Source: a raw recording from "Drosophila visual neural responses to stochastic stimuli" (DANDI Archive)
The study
The authors image motion-detection neurons in the optic lobe of living flies during visual stimulation. They alter ion channel expression in single cell types to ask how input timing sets the speed tuning of motion detection. T4 cells respond to moving light edges, T5 cells to dark edges.

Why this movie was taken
It is one recording of many, from a female that, by its label, is a genetic control carrying the slo (slowpoke potassium channel) overexpression transgene with no target cell type. T4 and T5 express GCaMP6f (brighter when calcium rises), imaged by two-photon at 930 nm. Left: fluorescence, fixed contrast. Right: dF/F against each pixel's 25th percentile in this clip, from -39.9% (black) to +463.0% (white). The clip covers 0 to 59.69 s, 195 frames about 0.31 s apart, each averaging 4 raw frames; times assume 13 Hz (the series header's 3 Hz is taken as an error). It is only the first 780 of 12762 raw frames. The session included sine-wave gratings, but stimuli during this clip are not stored. Stripes or uniform flicker are probably stray light; motion correction can leave jumps and black margins. Scale and orientation are not recorded.

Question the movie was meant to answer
Where and when, if at all, does T4/T5 calcium change in this control fly?

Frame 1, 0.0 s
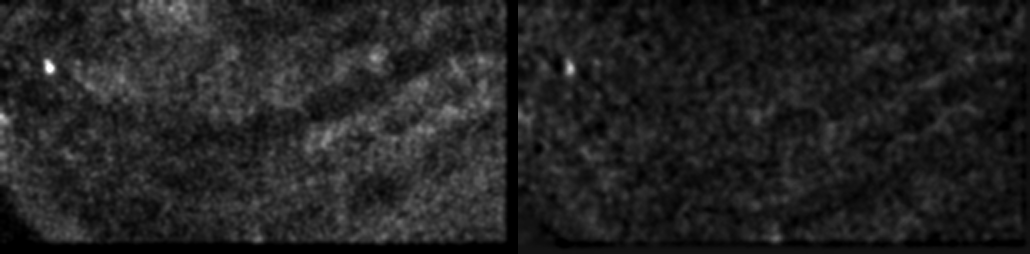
T4 and T5 neurons are the fly's first direction-selective cells, and here they sit near resting calcium. From other work, T4 dendrites in medulla layer 10 compare inputs carrying light increments with different delays, while T5 dendrites in the lobula do the same for decrements. Each cell sends its axon to one of four lobula plate layers, according to its preferred direction. Motion that way depolarises the cell, calcium enters through voltage-gated channels, and GCaMP6f brightens within a fraction of a second but fades more slowly. Slowpoke is a calcium- and voltage-activated potassium channel that helps repolarise membranes, so overexpressing it in an input neuron could alter that neuron's timing. In this control no cell type drives the transgene, so input timing should be near normal.

The labelled processes form dim, broad bands separated by a darker oblique gap, probably neighbouring neuropils or layers with few labelled processes between them, though without orientation I cannot name them. Their dF/F is low and patchy almost everywhere, with no layer or column standing out, as expected of cells not being strongly driven. One compact bright spot toward one edge rises above its own baseline; it could be a bouton, a cell body or non-neuronal fluorescence, and a single frame cannot decide.

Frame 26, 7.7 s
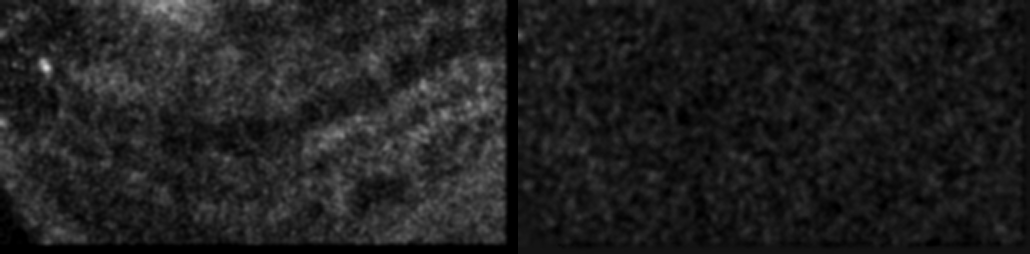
T4 and T5 neurons stay close to resting calcium for most of these eight seconds, after a weak local response at the start. Two small patches along the upper band's edge facing the gap rise by 0.6 s, stay raised until about 2.5 s and then fade; a smaller one, across the dark gap, follows at 3.7 s with a trace until about 5.2 s. All are gone now. They stand several times above the dF/F grain and the tissue hardly moves, so calcium entry into a few neurites is likelier than displacement. This could be a brief drive at the start of the recording or the tail of an earlier one.

There is no layer-wide rise. Coherent motion across much of the visual field would probably excite many neighbouring cells of one preferred direction and brighten a whole lobula plate layer; instead dF/F settles to a uniform grain.

The compact spot persists in raw fluorescence, slowly dimming, while its dF/F has vanished. Its earlier rise, flanked by a dark edge, was therefore probably slight displacement plus slow fading of a bright structure rather than calcium entry.

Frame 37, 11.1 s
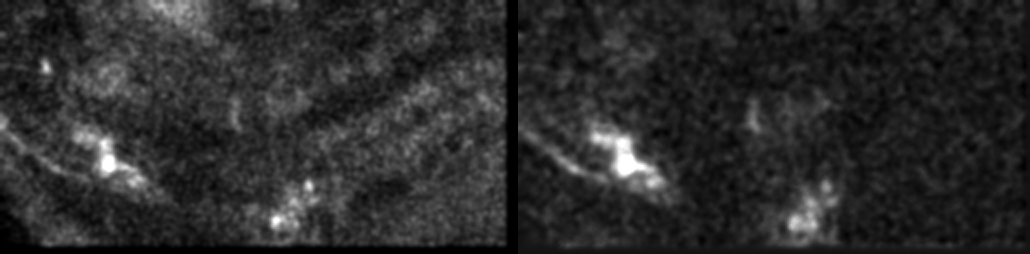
T4 and T5 neurons now leave rest, in small groups rather than as a whole layer. From about 8.6 s calcium climbs at the tissue's lower margin, then in a patch of the upper band and a forked process near the dark gap; the margin's beaded cluster is strongest near 9.8 s. The upper patch then fades, while activity near the gap and in the cluster shifts sideways to neighbouring processes. A second focus starts later: at 10.8 s a beaded row lights up below the compact spot, and by 11.1 s a branched arbor just farther along, with a thin neurite beside it, is brightest. All three were silent at 10.5 s.

The compact spot and bands hold their places, so calcium entry explains this better than tissue displacement. The beads are probably boutons or dendritic branches, and the neurite may feed the arbor. Sequential activation would fit an edge or grating crossing neighbouring receptive fields, but the stimulus is unknown.

The granular rim rises and falls with the lower-margin cluster. T4 and T5 cell bodies lie in the lobula plate cortex [PMC6797552], so the rim may be such cell bodies, active with their arbors. The oblique band beyond the gap stays quiet, perhaps because its cells prefer another direction or view another region.

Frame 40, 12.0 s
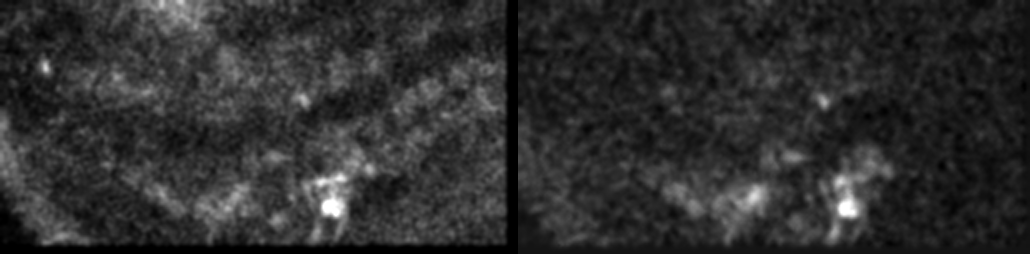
T4/T5 activity is sweeping through neighbouring processes along the tissue's lower margin, each group active for well under a second. The arbor that dominated at 11.1 s dims as adjoining beaded processes fill with calcium at 11.4 s. By 11.7 s the peak lies in two beads farther along, and by 12.0 s these have nearly faded while weaker signal appears nearer the second cluster. That cluster's activity shifts the same way, ending in one bright bouton-like spot with fine neurites below it. The thin neurite is nearly gone by 11.7 s, roughly with the arbor, so it may well feed it.

The compact spot and bands stay put, so this is probably successive cells being recruited rather than tissue movement. In these retinotopic neurons, a passing edge could do this; two foci advancing together would suit a grating, though the stimulus is unknown. The near end of the oblique band now brightens modestly, so its silence was not complete.

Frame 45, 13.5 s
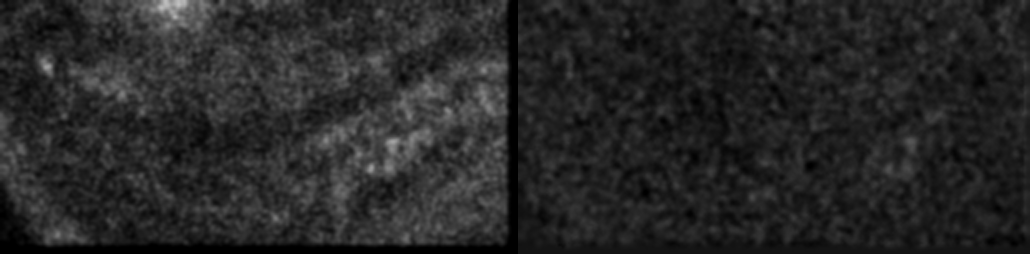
T4/T5 calcium makes another advance and then falls almost to rest, nearly five seconds after the first cells became active. From the bouton-like spot, the peak moves into the near end of the oblique band by 12.3 s and slightly farther along it by 12.9 s, while neurites below fade more slowly. The upper band becomes active again at 12.3 s in several patches. Its signal then shifts the same way along the tissue and is faint by 12.9 s. By 13.5 s only a trace remains in the oblique band.

The compact spot holds its place, so this is fading calcium rather than tissue leaving focus. Drive to these cells probably stopped because the stimulus ended or left their receptive fields, and calcium was then pumped out as GCaMP6f unbound it; this frame alone cannot tell an end from a lull. Recruitment of the oblique band late in the sweep favours my earlier suggestion that its cells view another region over a different preferred direction. Its far end has not yet brightened, so its cells may lie farther along the same retinotopic path.

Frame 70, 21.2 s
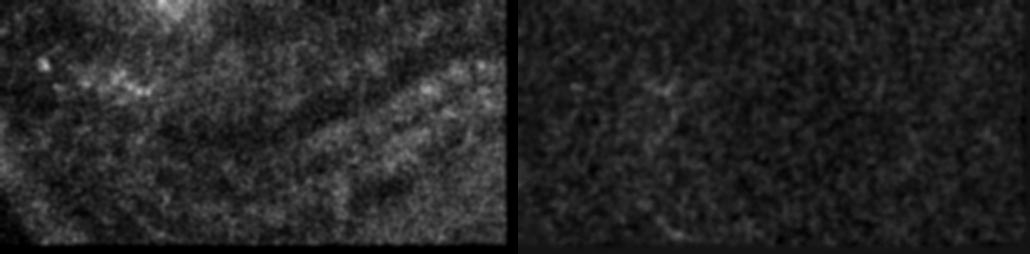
T4/T5 neurons complete the sweep at the far end of the oblique band, and then fall silent. From 14.2 s, after a lull of under a second, calcium is high in a row of evenly spaced beads along the band's edge facing the dark gap, peaking at 14.5 s. Fine neurites below them lead into a bundle of fibres that is also bright. The beads are probably dendrites or terminals of neighbouring columns sharing one layer, and the bundle their axons. The tissue shifts slightly between 14.2 and 15.4 s, but by much less than the length of the row, so displacement cannot make it. The row has mostly dimmed by 16.0 s and its last trace fades over the next two to three seconds, fitting a brief drive followed by slow calcium clearance. The near end responded at about 12.3 s and the far end two seconds later, as a stimulus moving along one retinotopic axis would do.

After quiet at 20.0 s, weak signal appears at 21.2 s in the upper band near the compact spot and in a thin neurite reaching the lower margin. These are not the processes that began the earlier bout, so a different group of cells may be starting; it is still faint.

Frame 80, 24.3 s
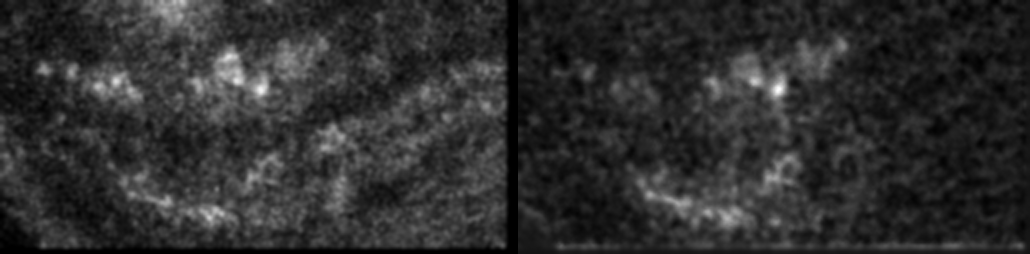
T4/T5 neurons begin a second bout, confirming that the faint signal at 21.2 s was its onset. A patch of the upper band fills with calcium first, peaking near 22.2 s and waning by 22.8 s. Meanwhile a long, curved neurite brightens between the upper band and the lower margin, most strongly at 22.8 s. It is probably an axon linking dendrites in one neuropil to terminals in another.

By 23.4 s beads at the neurite's upper end and a ring-shaped arbor beside its lower part are strongly active. The beads fade first, while activity in the arbor spreads along the margin at 23.7 s. By 24.3 s weaker signal lies farther along the margin and near the gap, and the upper band is active farther along too. This repeats the earlier sweep's direction, as a recurring moving stimulus crossing a retinotopic array could do.

Faint stripes in the oblique band's dF/F around 23.4 s probably reflect a slight tissue shift, so that band shows no clear response yet.

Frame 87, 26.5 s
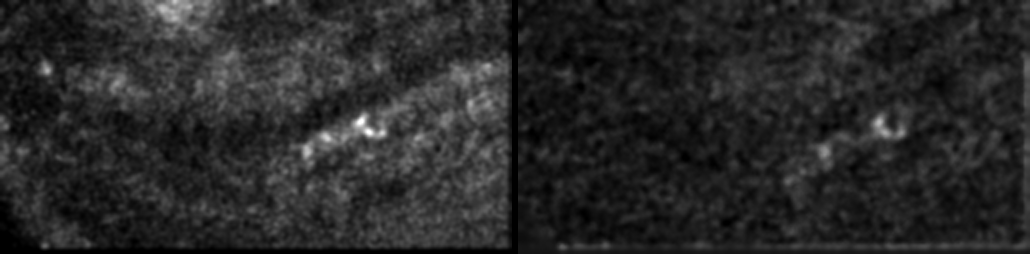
T4/T5 activity now moves into the oblique band while the other regions fall quiet, repeating the first bout's order. An arch-shaped arbor at the band's near end starts to fill with calcium at 24.6 s, and with a neighbouring bead it is bright at 24.9 and 25.2 s. By 26.2 s the strongest signal is in a small ring farther along the edge facing the gap, and at 26.5 s the ring and a short row of beads are almost alone.

The near end joins about 3.5 s after the bout's onset, much as before, so a stimulus crossing the retinotopic array about every 12 s is plausible.

The sweep is not strictly one-way: the lower-margin peak stays put before fading, and the upper band's middle patch outlasts its far part until about 26.2 s.

Frame shifts at 24.9 and 25.2 s suggest that the brain moved, but the arbor began brightening beforehand and remained active after realignment, supporting calcium entry.

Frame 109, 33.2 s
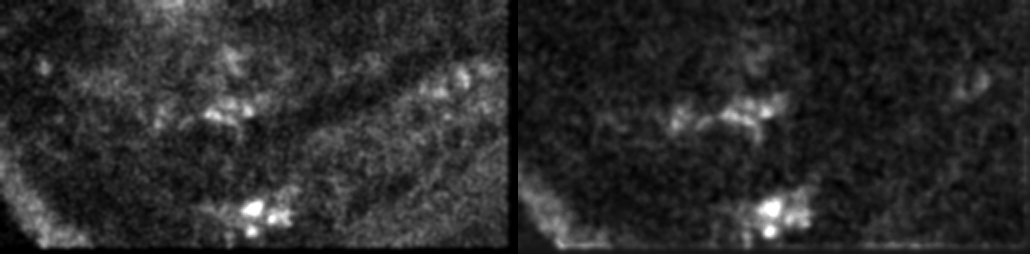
T4/T5 neurons finish their second bout, rest for about four seconds, then start a third from the opposite end. As the ring dims, weaker signal reaches the oblique band's far end at 26.8 to 27.4 s, completing the same near-to-far order as the first bout. The band is silent by 28.6 s, and dF/F stays at its grain through 32.0 s.

At 32.6 s the far-end beads respond first, almost alone, with faint fibres below them. The upper band near the gap and the lower margin join at 32.9 s, and by 33.2 s, when the beads are fading, the margin's beaded cluster is strongest and an arching row is bright where the upper band meets the gap. One branch bends toward the margin, perhaps an axon leaving the row.

The third onset, 11 to 12 s after the second, supports a recurring stimulus. The far end came last in the first two bouts and now comes first, as if the stimulus had reversed direction; another edge could also do this.

The rim also brightens, in step with the lower-margin cluster. It did not change when the tissue shifted most, at 14 to 15 and 22 to 24 s, so calcium in cell bodies there is likelier than movement.

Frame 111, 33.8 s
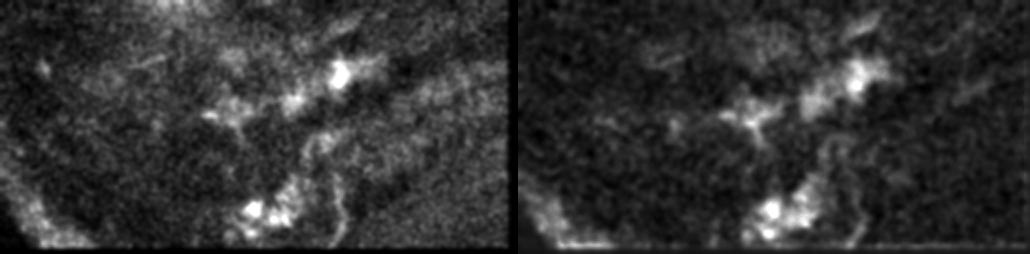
T4/T5 neurons pass activity along the lower margin and upper band in the first two bouts' direction, while the oblique band is recruited in the opposite order. At 33.5 s calcium spreads to the next processes along the lower margin, and an arched patch deeper in the upper band switches on and largely fades by 33.8 s. Two strong foci then appear farther along that band's gap edge within one frame, while the earlier row weakens but keeps its branch.

The arch-shaped arbor at the oblique band's near end and a thin neurite below it begin to fill at 33.8 s, about 1.2 s after the far-end beads, which are now fading. In the first two bouts the near end led and the far end followed about two seconds later. A stimulus moving the other way would produce this; the groups moving in the usual direction may belong to another layer or map, since the second optic chiasm inverts the anteroposterior axis between medulla and lobula [PMC6797552].

Short oblique streaks suggest slight movement, but the new foci are too strong for that alone. The rim has risen with the lower-margin cluster and peaks with it at 33.5 s, which favours active cell bodies over displacement.

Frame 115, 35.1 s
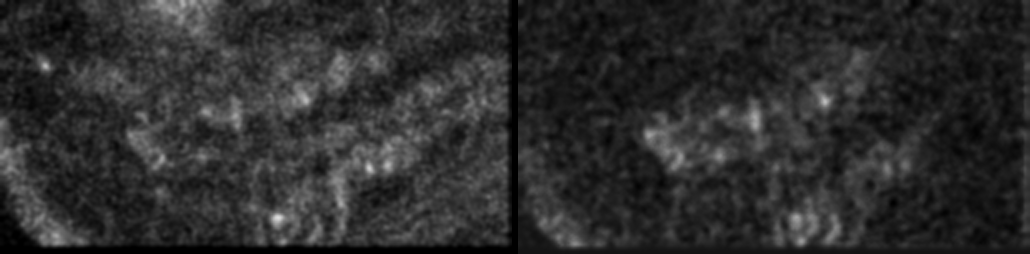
T4/T5 neurons peak and then fade together, while the active processes extend into fibres crossing the gap. Calcium in the two upper-band foci is highest at 34.2 s, as the lower-margin cluster wanes. From 34.2 to 34.8 s the arch-shaped arbor, roughly parallel neurites and a fine mesh light up between the upper band, the lower margin and the oblique band's near end, where beads also respond. These fibres are probably axons of neighbouring columns running between dendrites and terminals, so they would show signal linking these regions. By 35.1 s most of the mesh is gone and the foci are weak, fitting reduced drive and calcium clearance.

A slight focal shift could help reveal so many fibres at once, although the compact spot remains visible.

A new patch then appears on the near side of the gap, behind the foci, and by 35.1 s reaches farther back, against the earlier sweep. A following edge or another motion direction could recruit these cells.

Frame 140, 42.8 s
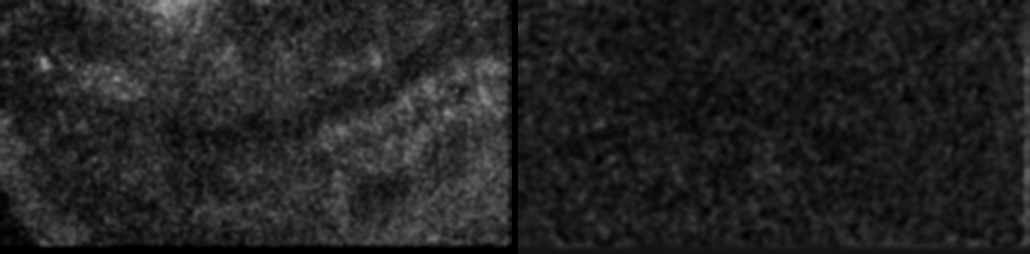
T4/T5 neurons carry the third bout backward to the compact spot and then drop to rest. From the patch behind the foci, calcium moves to a short diagonal row at 35.4 s, to a diffuse patch beneath the spot at 35.7 s, and to one short, spindle-shaped process beside the spot at 36.0 s, each group fading as the next lights up. This reverses the forward sweeps of the first two bouts and agrees with the far end having led this time, so motion in the opposite direction is the simplest explanation. The backward row is not the one that carried the forward sweeps: it runs parallel to that row, between it and the upper band. Neighbouring layers with opposite preferred directions would look like this; in the lobula plate, layers 1 and 2 hold front-to-back and back-to-front cells [PMC5582866].

By 36.3 s the spindle is almost alone. It dims sharply by 36.9 s and leaves only a weak, wavering signal until about 38.8 s, fitting a strong calcium load that clears in the last cells reached. The rim falls as the lower margin does.

From 40.3 to 42.8 s no region clearly exceeds the dF/F grain, although the bands remain visible. Silence fits the rest phase of the roughly 12 s cycle, which predicts another onset near 45 s.

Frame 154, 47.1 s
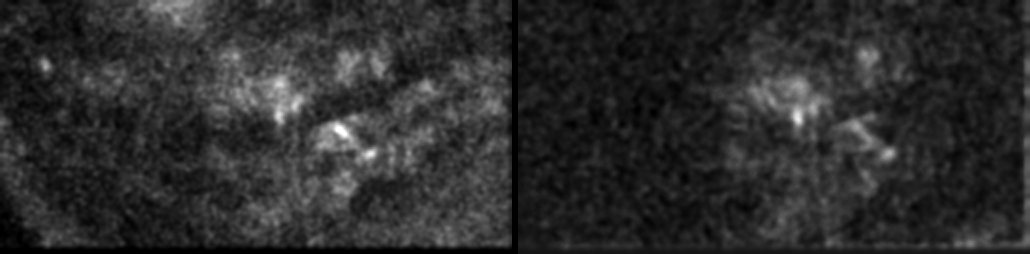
T4/T5 neurons rest until about 44.3 s, then begin a fourth bout, weakly and at the far end. At 44.6 to 45.2 s the oblique band rises slightly toward its far end and one bead beyond it flashes, 12 s after the far end opened the third bout and close to the predicted 45 s. This strengthens the case for a recurring stimulus, again entering from the far side.

The upper band is faintly raised at 45.8 s. At 46.2 to 46.5 s calcium is high in an upper-band patch, in beaded fibres descending from it toward the lower margin, and then in part of the arch-shaped arbor at the oblique band's near end. By 47.1 s the upper patch has dimmed while its neighbours farther along fill, most strongly at one bead on the gap edge. Fainter signal below moves the same way, as expected if the fibres are axons linking retinotopically matched regions. The arbor extends into a second branch ending in a bright bead, and a separate upper-band focus strengthens.

The arbor peaks about two seconds after the far end, so the oblique band again runs from far to near, opposite to the first two bouts. The compact spot stays put, arguing against displacement.

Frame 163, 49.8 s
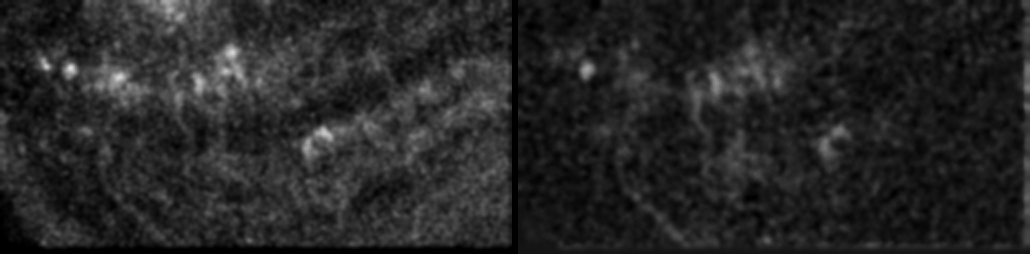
T4/T5 neurons now carry the bout backward, toward the compact spot, as they did in the third. At 47.4 s calcium spreads through the upper-band patch and into beads behind and below it. By 47.7 to 48.0 s a beaded row of processes nearer the spot is intensely active beneath a weaker arc of the upper band, and at 48.3 s the peak is one bead still nearer. This repeats the third bout's backward sweep about 12.5 s later, in the same stratum, which lies parallel to and inside the row that carried the first two bouts forward. Two adjacent strata, each swept in one direction only, are what opposite preferred directions in neighbouring lobula plate layers would give, though the anatomy here is not labelled.

The row has mostly faded by 48.6 s, and by 48.9 s little activity remains. This lull is brief: by 49.8 s calcium rises again in several upper-band processes, including a neurite descending from them, and in the arch-shaped arbor. A thin, curved fibre toward the lower margin, visible from 49.2 s and resembling the one active in the second bout, is probably an axon. A round process beside the unmoved compact spot also lights up; it lies apart from the third bout's spindle, so it is probably another process.

The fast restart suggests a second group of cells with different tuning or receptive fields.

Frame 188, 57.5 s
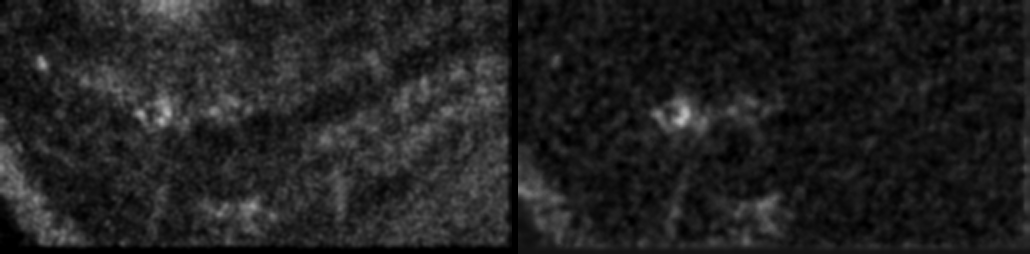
T4/T5 neurons end the fourth bout, rest for about four seconds, then start a fifth. By 51.1 s calcium lingers weakly in the upper band and the arch-shaped arbor, while the round process beside the compact spot is still bright. That process fades by 51.7 s, and the arbor at the oblique band's near end lasts longest, still clear at 52.0 s with only a trace at 52.3 s. The round process is therefore neither the last responder nor unusually slow to clear. The neurons are silent at 55.1 and 56.3 s.

Beads on the upper band's gap edge stir at 56.9 s and are bright by 57.2 s, with a thin neurite descending from them toward the lower margin. By 57.5 s they form a strongly active ring with weaker neighbours, and a branched arbor at the lower margin has joined. The oblique band is still quiet. Onset about 12 s after the fourth suggests the 49.8 s restart belonged within that bout, not outside the cycle.

The rim is raised again, as with the lower margin's cluster in the first and third bouts but not in the second or fourth. Little displacement accompanies it, so the rim is probably active cell bodies of the same group rather than an effect of movement.

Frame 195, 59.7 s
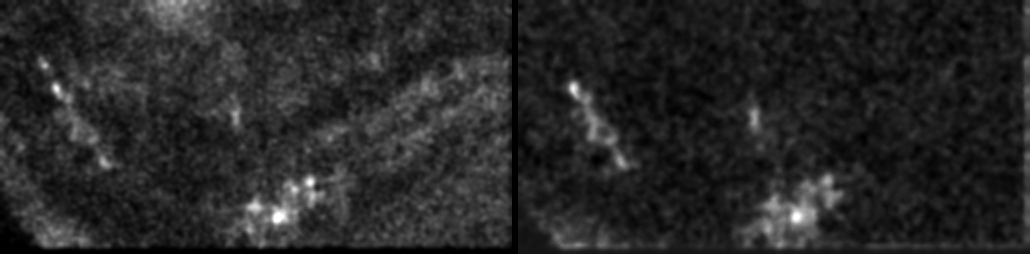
T4/T5 neurons again pass activity along the tissue in the first bout's direction, and a row beside the compact spot then joins, just as it did then. By 57.8 s the first ring of beads wanes as a second ring farther along the upper band's gap edge fills with calcium, and the lower-margin arbor brightens sharply. That arbor peaks near 58.2 to 58.5 s, when the deeper upper band is also weakly active. By 59.1 s its activity has spread toward the oblique band's near end, while the second ring fades, leaving only a short neurite by 59.4 s, perhaps a segment of axon. Successive recruitment of retinotopic neighbours would explain this.

At 59.7 s a beaded row extending from beside the compact spot lights up, after only a faint hint at 59.4 s. The same pattern of row and lower-margin cluster appeared at 10.8 s, about 49 s earlier, where it opened the forward sweep; it probably marks the start of another. The third bout shared the cluster but reached this place last, by the backward sweep. The rim rises and dims with the lower-margin arbor, as in those bouts. The clip ends with this bout unfinished, so I cannot say whether the forward sweep follows.

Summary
T4 and T5 neurons compare light increments or decrements arriving with different delays, and from other work, motion in a preferred direction depolarises them and lets in calcium, which GCaMP6f reports. Here, after a weak local response in the first seconds, they rested until about 8.6 s and were then active in five bouts. In the first two (from 8.6 and 21.2 s) a row of processes beginning below the compact spot was swept forward toward the oblique band, whose near end responded next and whose far end came last, at 14.2 and 26.8 s. In the third and fourth (from 32.6 and 44.6 s) the far end came first, and a parallel row between the first row and the upper band was swept backward to the compact spot, at 35.1 to 36.0 and 47.4 to 48.3 s. The fourth restarted at about 49.5 s and ended near 52 s. The fifth (from 56.9 s) repeated the first bout's pattern until the clip ended. A lower-margin cluster and the rim were prominent in the first, third and fifth bouts, a curved neurite in the second and fourth. Processes in the swept rows stayed above half their peak for about 0.6 s, others for about a second.

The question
T4/T5 calcium does change in this control fly, and the movie shows where and when clearly. It rises in beads, arbors and neurites of the upper band, lower margin, oblique band and the area beside the compact spot, in bouts starting near 9, 21, 33, 45 and 57 s. The 33.2 and 59.7 s frames show strong local activity; 42.8 s shows rest and 13.5 s a brief lull. Four other control flies of this dataset are active at most of the same clip times, so a shared stimulus sequence, not a spontaneous rhythm, very probably drives it. Without stimulus records I cannot assign direction in visual space, speed or contrast, or separate T4 from T5. One control fly says nothing about the effect of slowpoke.

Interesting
First, onsets recur every 11 to 13 s, and the sweep runs forward in two bouts, then backward in two, before the first pattern returns about 49 s later. This suggests a repeating set of stimuli that differ in direction and perhaps in contrast, one bright and one dark edge each way. I am confident of the reversal and of stimulus locking, but the return rests on one repeat and the contrast is a guess. Aligning the whole session to stimulus logs would test it.

Second, forward and backward sweeps occupy adjacent, parallel strata. In the lobula plate, neighbouring layers hold T4/T5 terminals with opposite preferred directions [PMC5582866], so these may be two such layers. I am moderately sure, because the orientation is unrecorded. A layer-specific marker, or gratings moved each way, would test it.

Third, the rim rises and falls with the lower-margin cluster and does not change when the tissue shifts most. T4 and T5 cell bodies lie in the lobula plate cortex [PMC6797552], so it may report calcium in their cell bodies. My confidence is moderate, because a change of depth is not excluded. Volumetric imaging with a second, calcium-insensitive fluorophore would separate these.

